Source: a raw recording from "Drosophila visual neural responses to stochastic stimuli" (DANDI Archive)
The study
The authors alter ion channel expression in single cell types of the fruit fly motion-detection circuit and ask how the timing of excitatory and inhibitory inputs relates to the speed tuning of direction-selective T4 (light edges) and T5 (dark edges) cells. Mi1 is one of T4's excitatory inputs.

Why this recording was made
It is one of many sessions comparing manipulated flies with controls. By its label this female is a genetic control: Mi1 driver, no manipulation. T4 and T5 in the optic lobe of the living fly express GCaMP6f (brighter when calcium rises), imaged by two-photon at 930 nm. Left: fluorescence, fixed contrast. Right: dF/F against each pixel's 25th percentile in this clip, from -44.5% (black) to +467.6% (white), dim pixels damped. The clip covers 0 to 59.69 s, the start of a longer recording: 195 frames, each averaging 4 raw frames (about 0.31 s, assuming 13 Hz; a series header says 3 Hz). 1 px smoothing, enlarged 2x; scale unknown; orientation may be rotated or mirrored. Stored frames appear already motion-corrected, so black margins and jumps can occur. The session included isolated bars, but stimulus times are not stored; stripes or uniform flicker are probably stray stimulus light. The clip was not chosen for its content and may be uneventful.
Question for this movie: does the calcium signal change during this minute and, if so, where, when and for how long?

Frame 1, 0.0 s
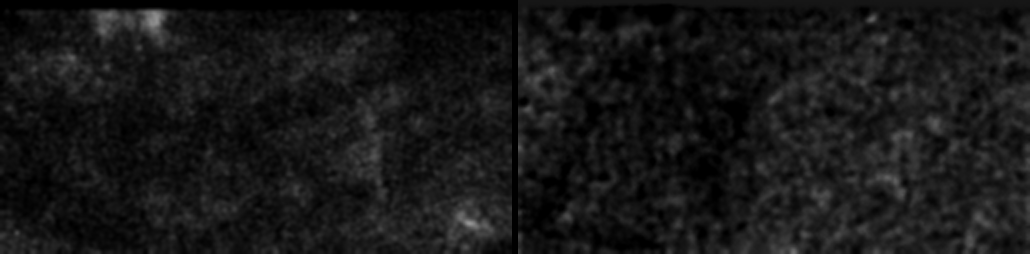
T4 and T5 cells, the first direction-selective neurons of the fly's motion pathway, are close to calcium baseline as the recording opens. From other work, T4 dendrites in the innermost medulla gather excitation from Mi1 and Tm3 and inhibition from cells such as Mi4, Mi9 and CT1; T5 dendrites in the lobula do the same for dark edges. The relative timing of these inputs makes a cell depolarise most for one direction and a range of speeds, opening voltage-gated calcium channels, and GCaMP6f reports the calcium rise. Axons of both types sort by preferred direction into four lobula plate layers. The study alters channels in cells such as Mi1 to shift that timing; this control, with unmodified Mi1, gives the normal reference.

Here most of the neuropil is dim, with brighter patches only at one edge and near the opposite corner. These patches are nearly absent from the dF/F map, so they probably reflect denser indicator or higher resting calcium rather than a response. The dF/F map is low and grainy, slightly higher over one half, without a discrete active arbor; one frame cannot separate that difference from noise or stray light. The layers cannot be identified with confidence.

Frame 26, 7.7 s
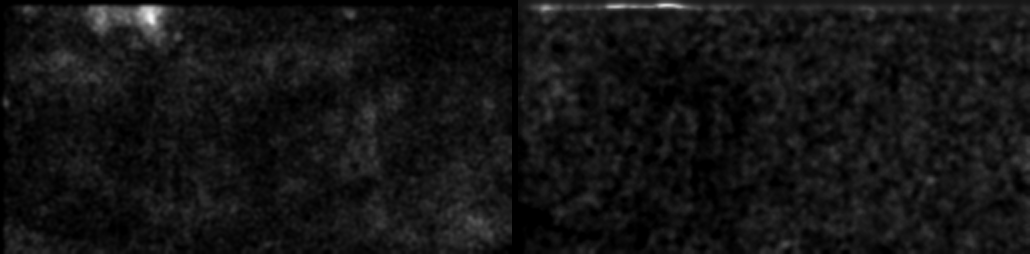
T4 and T5 cells show no discrete calcium transient in these first 7.7 s; the one consistent trend is a small, slow decline. The half of the neuropil that began slightly higher in dF/F stays so at 1.2 s, then sinks gradually until the two halves nearly match, so that difference was not just single-frame noise. Calcium may be relaxing as the circuit adapts to the start of scanning or to a change in light, but bleaching, fading stray light or a slight focus drift would look similar. The diffuse corner patch also dims, mostly by the last frame, and focus drift could explain this too.

The patch at the opposite edge looks brighter and extends further into view, but the brain is shifting here: the thin, intense dF/F line along that border from 6.5 s follows the moving image margin, so it is not a response. With no active arbor standing out, nothing here shows motion-driven excitation of T4 or T5.

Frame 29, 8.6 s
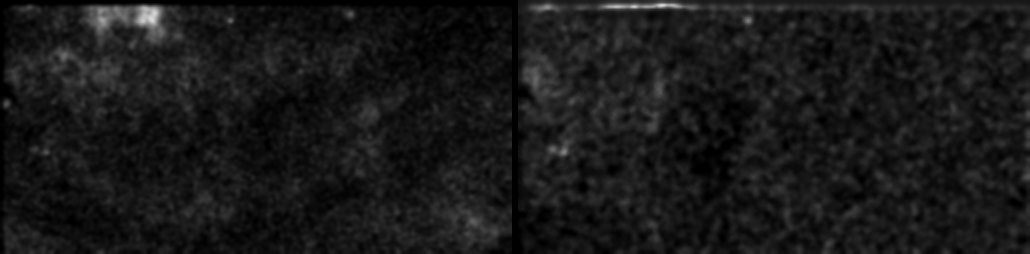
A small group of T4/T5 processes at the lateral side of the neuropil produces the first discrete calcium transient of the clip, and the whole near half starts to brighten with it. GCaMP6f is near baseline at 7.7 s, rises in a diffuse patch by 8.0 s, sharpens into a brighter arc at 8.3 s and is fading by 8.6 s. Mean fluorescence of the near half climbs about 26% over the same second, while the far half stays flat, so this is neither uniform stray light nor a whole-field shift, although local tissue movement beside the border could contribute to the arc.

As the arc fades, a small pair of spots deeper in the same side, faint at 8.3 s, becomes clearer at 8.6 s, along with a weak strip further inward. Such staggered activation, stepping inward, would fit an edge or bar crossing neighbouring receptive fields. Another control fly from the same experiment also brightens within this second, which favours visual drive over spontaneous activity, although stimulus times are not stored. T4 and T5 cannot be separated here.

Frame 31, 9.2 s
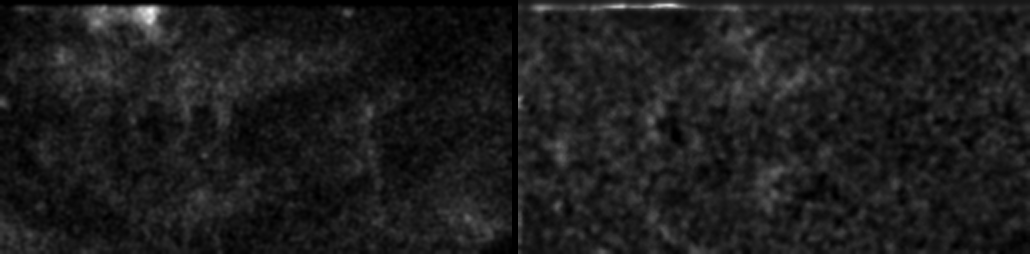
T4 and T5 cells across the near half keep brightening together: mean fluorescence there is about 45% above its 7.7 s level by 9.2 s, and the far half has begun to lift by about 10%. A shared calcium rise in many processes would do this in the near half; the weaker far-half lift could be stray stimulus light or out-of-focus signal.

Finger-like strands appear in the middle of the neuropil at 9.2 s, and rounded profiles further across, still present at 8.9 s, give way to a thin strand. Dim processes becoming visible as their calcium rises could give the strands, but the changed outlines further across suggest that a small axial shift of the brain contributes. A movement alone would not readily brighten half the field so steadily.

The earlier pair of active spots blurs into a weaker patch but stays above its own baseline. A short streak in mid-neuropil at 8.9 s broadens into several faint dF/F patches at 9.2 s, further inward than the activity at 8.0–8.6 s. They barely exceed the noise, so they only weakly support activation spreading inward.

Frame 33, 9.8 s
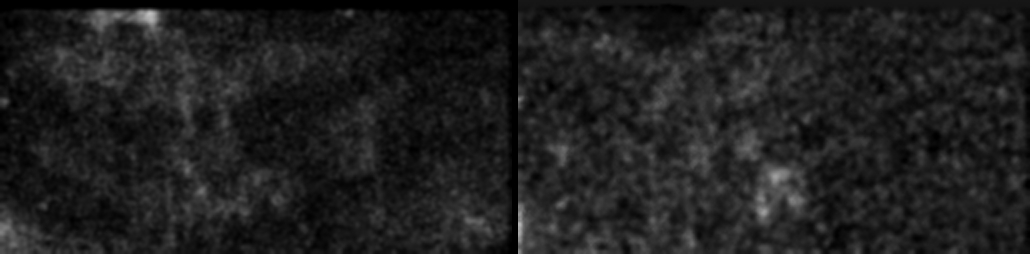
A small cluster of T4/T5 processes deep in mid-neuropil raises its calcium here, the clearest local rise since the 8.0–8.6 s transient, while the near half as a whole goes on brightening, to almost 60% above its 7.7 s level. GCaMP6f is only faintly up in the cluster at 9.2 s, then within one frame forms a compact bright spot with a diffuse tail at 9.5 s. By 9.8 s the spot has dimmed and the signal has spread into an open arch of three patches, still well above the surrounding tissue. Raw fluorescence brightens in the same place, so the faint 9.2 s patch there may have been the onset rather than noise.

Calcium entry in one process followed by activity in its neighbours would look like this, probably driven by something moving or brightening in the cells' field of view, since the surrounding rise is shared by so many processes. Some focus drift may add to it: the finger-like strands nearby largely hold their place, but rounded outlines around the arch could be new profiles entering focus. The rise at the lateral edge accompanies a corner patch reappearing, so movement may contribute there.

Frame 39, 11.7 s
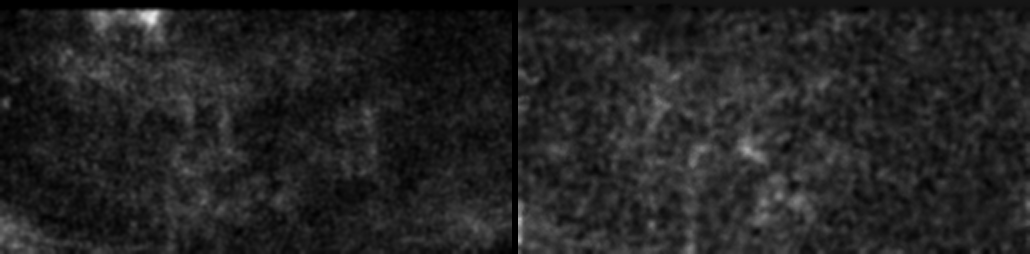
The T4/T5 cluster deep in mid-neuropil stays elevated far longer than the earlier transient: its dF/F remains above its surroundings for about 2 s after the 9.5 s onset, weakening at 11.4–11.7 s without fully clearing. Because GCaMP6f usually decays within a fraction of a second to about a second, one brief calcium pulse fits poorly. Sustained or repeated calcium entry would fit, and the changing outline could be successive processes joining in, with some axial movement.

A neighbouring spot fluctuates and is clearest at 11.7 s as the cluster fades. A separate patch on the lateral side is strongest at 10.2–11.1 s, then weakens without returning to baseline.

These local rises sit on a broad one. By 11.7 s mean fluorescence is about 70% above its 7.7 s level in the near half and nearly 30% in the far half. The far half brightens by a similar amount in dim and bright tissue, which is what stray light from a brightening screen would add. The near half gains about twice as much in absolute terms, with extra signal along its strands and patches, so indicator in T4 and T5 probably contributes there.

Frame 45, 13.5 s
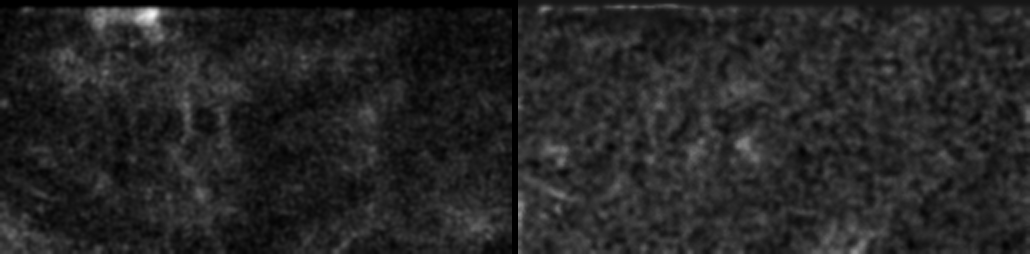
Calcium activity in T4 and T5 moves inward across the neuropil as the deep cluster drops out. Lateral processes had their brief peak near 10.8 s, processes around the mid-neuropil strands peak at about 12.0 s, and a small group further across brightens at 12.3–12.6 s, in raw fluorescence too, and is lost by 12.9 s. That order, over about 2 s, is what an edge or bar crossing neighbouring receptive fields would produce, and recordings from other flies show activity crossing the neuropil in these same seconds. The cluster itself is smeared at 12.0 s and near background by 12.3 s; because 12.0 s looks motion-blurred, some loss of focus may add to calcium clearance.

The neighbouring spot outlasts it, fluctuating but recognisable to 13.5 s. Since the paired strands beside it hold their place, this probably reflects repeated or sustained calcium entry in a few processes. A lateral patch also stays raised.

Both halves are now far above their opening level, the near half by about 70%. The nearly uniform part of this rise is probably screen light. A thin oblique strand and a patch at the neuropil's near edge at 13.5 s are new outlines and favour movement.

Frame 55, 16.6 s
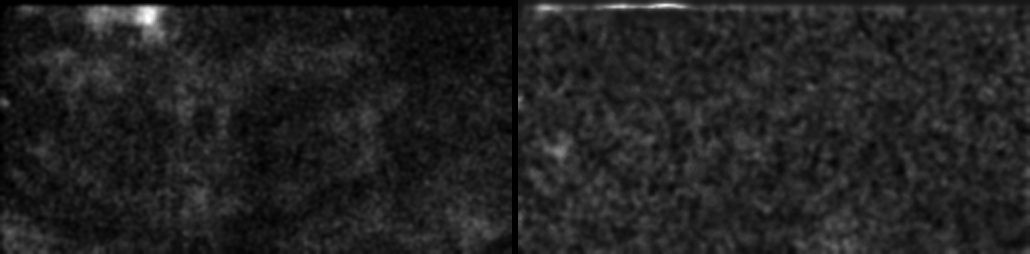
T4 and T5 cells show no new discrete transient, and the field dims only slowly: the near half loses less than a tenth of its brightness between 13.8 and 16.6 s and remains well over half above its level at 7.7 s, and the far half also stays raised. So the tissue has not returned to the opening baseline. Lasting screen light would explain the part common to both halves, and sustained calcium in T4 and T5 could explain the extra signal in the near half.

The spot beside the paired strands, which joined the activity at about 9.8 s, weakens unevenly: it is fainter at 14.2 s, recognisable at 14.5 s and weakly so at 15.7–16.6 s. This slow, uneven fade outlasts a single GCaMP6f decay, so it fits waning repeated calcium entry, or less likely a profile gradually leaving focus.

The lateral patch fluctuates but holds its site throughout. It stands above its surroundings, so it is more than the shared light and probably reflects sustained calcium in a few processes. The oblique strand is gone by 14.2 s and another thin strand appears only at 14.5 s, which suggests displaced processes. Nothing spreads in order across the neuropil in these seconds.

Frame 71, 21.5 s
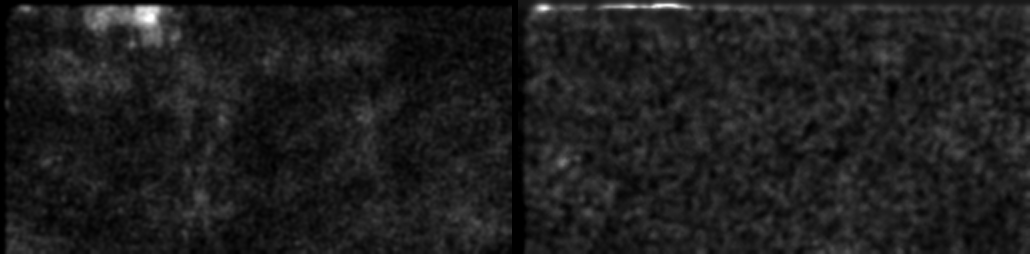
T4 and T5 cells show no new discrete transient for these 5 s and no ordered spread, but they are not back at the opening baseline. Mean fluorescence of the near half sinks gradually and is still about 40% above its 7.7 s level at 21.2 s; the far half is about 20% above. The paired strands in mid-neuropil persist in raw fluorescence, with only small changes in outline, so focus there seems fairly steady. A slow fall in screen light, bleaching and adapting calcium could each contribute to the decline, and their shares cannot be separated here.

The lateral patch remains the most persistent local signal. It fluctuates and looks weak in single frames near 20 s, but averaged over its site it stays above its own baseline, and at 21.5 s a smaller spot stands out at nearly the same place, with a weak counterpart in raw fluorescence. Sustained or intermittent calcium entry into a few processes would produce this. The image margin has shifted by 21.5 s, so a small displacement probably accounts for the spot's change of shape. Faint dF/F patches on the opposite side do not hold their position and barely exceed the noise.

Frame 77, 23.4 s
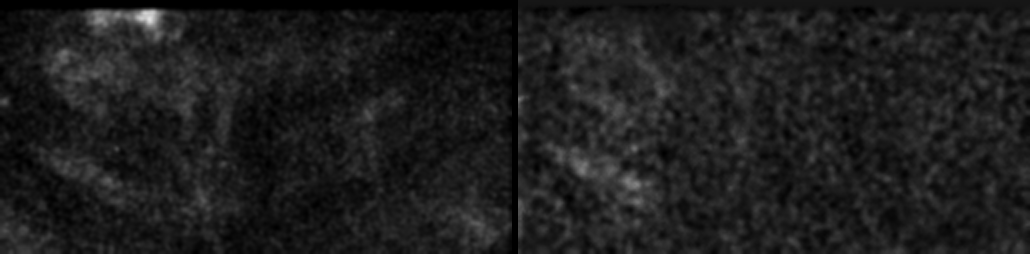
A band of T4/T5 processes on the lateral side brightens at the end of this interval, more extensively than the small patches seen there before, and probably through a shared calcium rise. GCaMP6f first shows weak, scattered dF/F patches at 23.1 s, then by 23.4 s an oblique strip, slightly further inward, with a fainter, broader rise in the neuropil beside it. Mean fluorescence of the near half jumps about 10% within two frames while the far half stays flat, which argues against uniform stray light.

Calcium entering many neighbouring processes, the outermost first, fits an edge or bar entering their receptive fields, and recordings from several other flies also show activity starting at one side of the neuropil at 23–24 s. The image margin does shift just before, at 22.5–23.1 s, so movement may have sharpened the outline. However, the strip lies along a faint band already present in raw fluorescence before the shift, so processes in place that brighten are the better explanation.

The earlier lateral spot had faded to a weak, diffuse patch by 22.2–22.8 s. The strip crosses near its site, so the two may share some processes.

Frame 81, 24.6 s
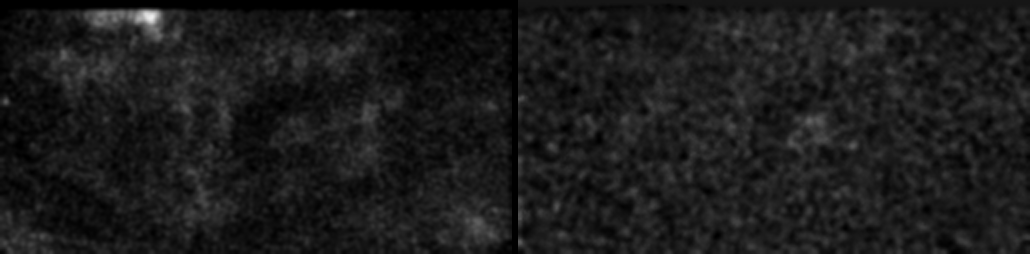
Activity in T4 and T5 passes from the lateral side into mid-neuropil and beyond, an ordered sweep lasting about 1.5 s. The lateral strip peaked at 23.4 s; at 23.7 s a diffuse rise lies further inward, with only remnants of the strip; at 24.0 s a short dF/F streak lights along one of the mid-neuropil strands; and a small group of processes further across is barely visible at 24.3 s and a compact patch at 24.6 s, with a weak raw counterpart. The same inward order, at the same time, is clear in recordings from other flies of the experiment, so a moving edge or bar crossing the receptive fields is the likely cause, with each group of cells depolarising briefly as it passes.

The strip is gone from dF/F and raw fluorescence by 24.0 s, fast but possible for GCaMP6f once calcium entry stops. Small displacements may change individual outlines, but the image margin is steady from 23.1 to 24.6 s and movement would not light successive groups in spatial order. The near half as a whole dims again at 24.0–24.6 s, after its brief rise. Whether these are T4 or T5 processes cannot be told from the signal alone.

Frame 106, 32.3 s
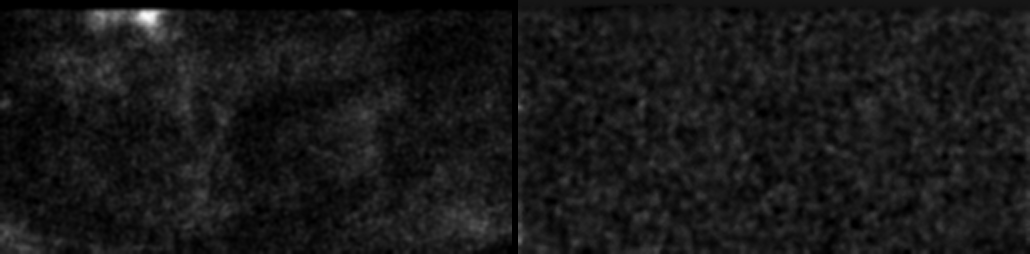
The small group of T4/T5 processes that brightened at 24.6 s, last in the inward sweep, stays raised for about 3.5 s. Its dF/F narrows to a compact spot at 25.8 s, with a small matching spot in raw fluorescence, weakens to a diffuse patch at 27.1 s and is lost in the noise by 28.3 s. As with the deep cluster at 9.5–12 s, this is long for one brief GCaMP6f pulse, so repeated or sustained calcium entry into a few processes is likely. The patch changes shape and shifts slightly, so a little drift through focus may contribute.

Meanwhile the field darkens: mean fluorescence falls by 28 s to about 155 in the near half, from 170 at 24.9 s, and to about 140 from 154 in the far half. A fall in both halves fits screen light dimming, with waning calcium a further possibility in the near half, which stays about 20% brighter than before 8 s. A small lasting focus change or higher resting calcium could explain that remainder.

From 28.3 to 32.3 s T4 and T5 cells show no distinct transient. The neighbouring strand keeps its place to 29.8 s, so the early part of this silence probably reflects resting calcium; by 32.3 s it has blurred, suggesting a modest focus change.

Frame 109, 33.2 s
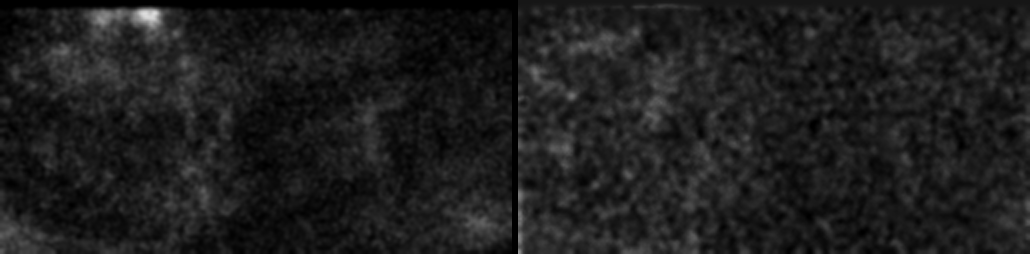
Many T4/T5 processes across the near half of the neuropil, the side with the lateral patches, begin to brighten together, ending the quiet stretch. dF/F there is flat at 32.3 s, barely raised in places at 32.6 s, then climbs through 32.9 to 33.2 s into diffuse patches and short bands, including some around the paired strands. Mean fluorescence of this half rises about 25% in under a second, while the far half changes only slightly.

A shared calcium rise in many neighbouring processes, from a visual input covering their receptive fields, is the likely cause. The onset repeats the one at 8.0–8.6 s closely, about 24.6 s later: the same half leads, and the lateral arc region and the lateral spot brighten again at their old sites. A repeating stimulus would give this, and other flies of the experiment also brighten again from about 32–33 s. A strand in the far half sharpens, then changes outline, so some brain movement accompanies the rise, but movement would not be expected to recur at the same interval in different flies. Stray light may add a uniform part. No ordered spread is clear yet.

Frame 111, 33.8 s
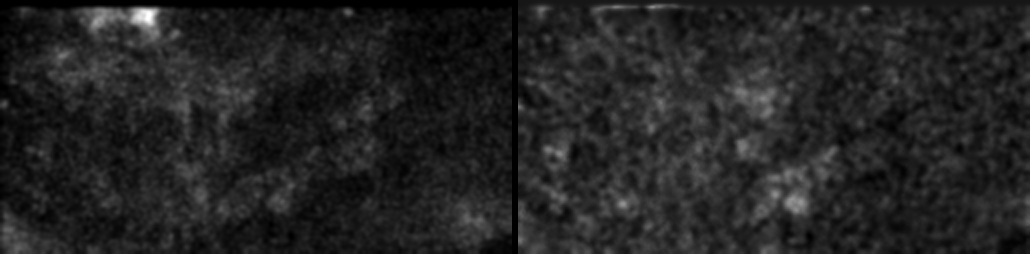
A broad set of T4/T5 processes in mid-neuropil brightens within one frame, most likely through calcium entry. dF/F there is near background at 33.5 s; by 33.8 s it shows an oblique band with a compact bright spot, plus a diffuse patch beside the paired strands. Raw fluorescence brightens in the same places, so the signal is real. The compact spot lies at the site of the deep cluster that was active at 9.5–12 s, about 24 s earlier, and the spot beside the strands also returns. Reactivation of the same processes fits a repeating visual stimulus better than new tissue happening to enter focus. The strand in the far half breaks into rounded patches as the band appears and the border line intensifies, so some brain movement probably contributes to the changed outlines.

The broad near-half rise keeps building, from about 25% above its 32.3 s level at 33.2 s to about 40% at 33.8 s, although some upper patches weaken, and the far half now lifts by nearly 20%. The common part may be screen light brightening again. The lateral spot persists through 33.8 s, probably local activity. The mid-neuropil patches appear together within one frame, so no sweep can be resolved here.

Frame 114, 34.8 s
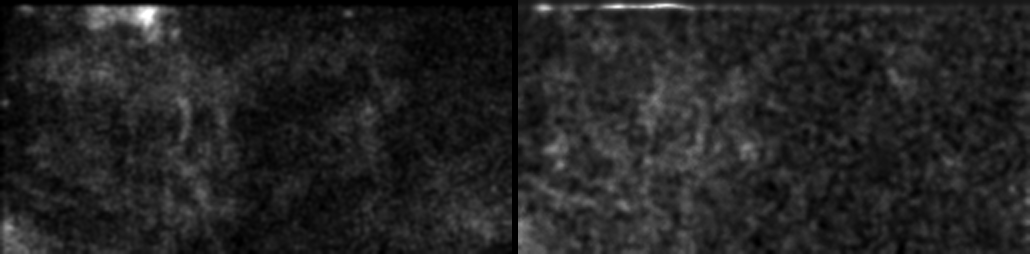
The mid-neuropil T4/T5 band loses its signal within about a second while activity shifts outward, toward the lateral side. The compact spot is still bright at 34.2 s as the band thins into a branched outline; by 34.5 s only a weak spot remains at the same site, and by 34.8 s it is lost, in raw fluorescence too. GCaMP6f decay in place fits this time course. Processes around the paired strands peak next, at about 34.2–34.8 s, and then those nearer the lateral side. This outward order is the reverse of the inward sweep at 23.1–24.6 s, and other flies show an outward sweep in the same seconds, so an edge or bar now moving the opposite way is likely. Reshaping of the strands and of the far corner patch suggests that some focus drift is superimposed.

The small group beside the strands outlasts the band, as does the lateral spot, so either could have prolonged calcium entry. The near half's broad rise has not weakened: its mean fluorescence holds at nearly 50% above the 32.3 s level. New oblique streaks near the lateral edge at 34.8 s could be the leading part of the outward activity or displaced processes.

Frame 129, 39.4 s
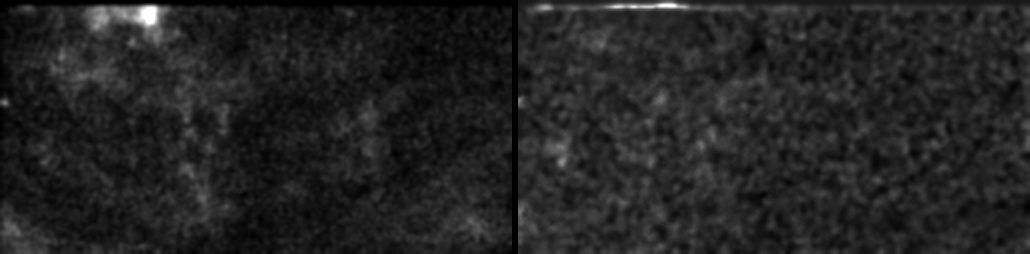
Activity in T4 and T5 completes its outward passage, reaching the most lateral processes at about 35.4–35.7 s, and then a broad elevation persists. Mean fluorescence of the near half is highest at about 35.1 s and sinks only slowly; at 39.4 s it is still about 35% above its 32.3 s level, and the far half stays about 15% above. This is not a return to calcium baseline. Screen light that stays bright would explain the part shared by both halves, while the extra signal along near-half strands and patches suggests sustained calcium in T4 and T5, waning as the cells adapt.

The processes beside the paired strands lose most of their signal after 35.7 s, and a small spot further inward fades over the next 2–3 s, too slowly for one GCaMP6f pulse. The oblique lateral streaks persist at 35.7 s, then disappear although the border line stays bright, which fits brief activity at the end of the sweep at least as well as movement.

The lateral spot fluctuates but holds its site to 39.4 s, with a faint raw counterpart, and exceeds its surroundings. Repeated or sustained calcium entry in a few processes is the likelier reading, although a profile shifted into focus is possible.

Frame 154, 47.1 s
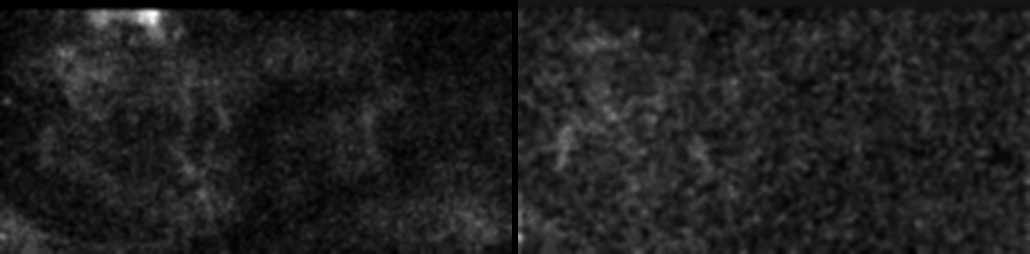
T4 and T5 cells stay broadly elevated through most of this interval, and at its end a weak outward sweep crosses the near half. Mean fluorescence there holds at about 30–40% above its 32.3 s level until about 45.5 s, with the far half raised too and a small common bump at about 43–45 s, so much of the plateau is probably steady screen light. From 45.5 s both halves begin to dim.

As they do, a small group in mid-neuropil brightens for one frame at 46.2 s, processes beside the paired strands at 46.8 s, and more lateral ones at 47.1 s, with patches near the neuropil's near edge. This outward order matches the one at 33.8–35.4 s but is fainter. Other flies show a clear outward sweep at 46–47 s, so a moving edge is the likely cause even though the image margin shifts here and alters outlines.

The lateral spot stays raised throughout, now for about 14 s. That is far too long for one GCaMP6f pulse; steady or repeated calcium entry in a few processes is likely, with a lasting focus change as a rival. At 47.1 s it becomes a thin oblique strand at nearly the same site, probably through displacement.

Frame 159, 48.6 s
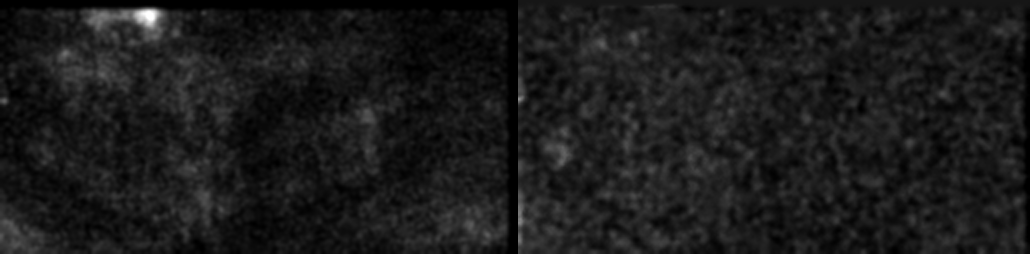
The outward sweep ends in the lateral T4/T5 processes at about 47.4 s, and the whole field then dims. Mean fluorescence of the near half falls by about a tenth from 47.4 to 48.6 s and that of the far half by slightly less, together with the weak, diffuse patches of the sweep. A fall shared by both halves fits screen light dimming, with GCaMP6f decay adding to it in the near half. The patch beside the paired strands is gone by 47.4 s, short enough for a small calcium transient, and its place in the outward order makes that likelier than movement alone, although the image margin had just shifted.

The lateral processes stay raised throughout. Their thin dF/F strand is still present but broken at 47.4 s, becomes a short branched spot by 47.7 s, and stays a compact, slightly changing patch to 48.6 s, with a faint raw counterpart. A strand turning back into a spot fits one structure cut at slightly different depths, so the shape change is probably displacement. The elevation itself has now lasted over 15 s at this site, which fits steady or repeated calcium entry in a few processes.

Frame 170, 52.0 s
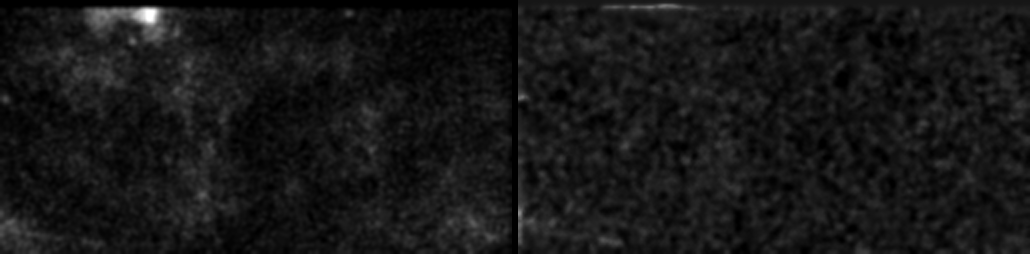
The lateral T4/T5 processes sink gradually toward their own baseline, ending an elevation of about 19 s. Their dF/F patch is still distinct at 49.2 s, with a short side branch, weaker by 49.8 s, and hard to see in single frames after that, but averaged over the site the signal declines steadily and approaches the noise only at about 52 s. A fall over some 3 s is slower than one GCaMP6f decay and fits calcium entry that wanes rather than stops. A thin streak near the lateral corner at 49.2 s, in raw fluorescence too, is gone by 49.8 s; it is probably displaced tissue and does not explain the slow decline.

The whole field darkens at the same time. Mean fluorescence drops about 10% in the near half and slightly less in the far half between 48.9 and 52.0 s, and the near half is back at its level before the 32.6 s rise. Because both halves fall together, dimming screen light probably contributes, and the lateral processes may have followed the same visual input. The mid-neuropil strands stay recognisable, so focus there is fairly steady. A short streak at the near edge at 52.0 s is too isolated to call activity.

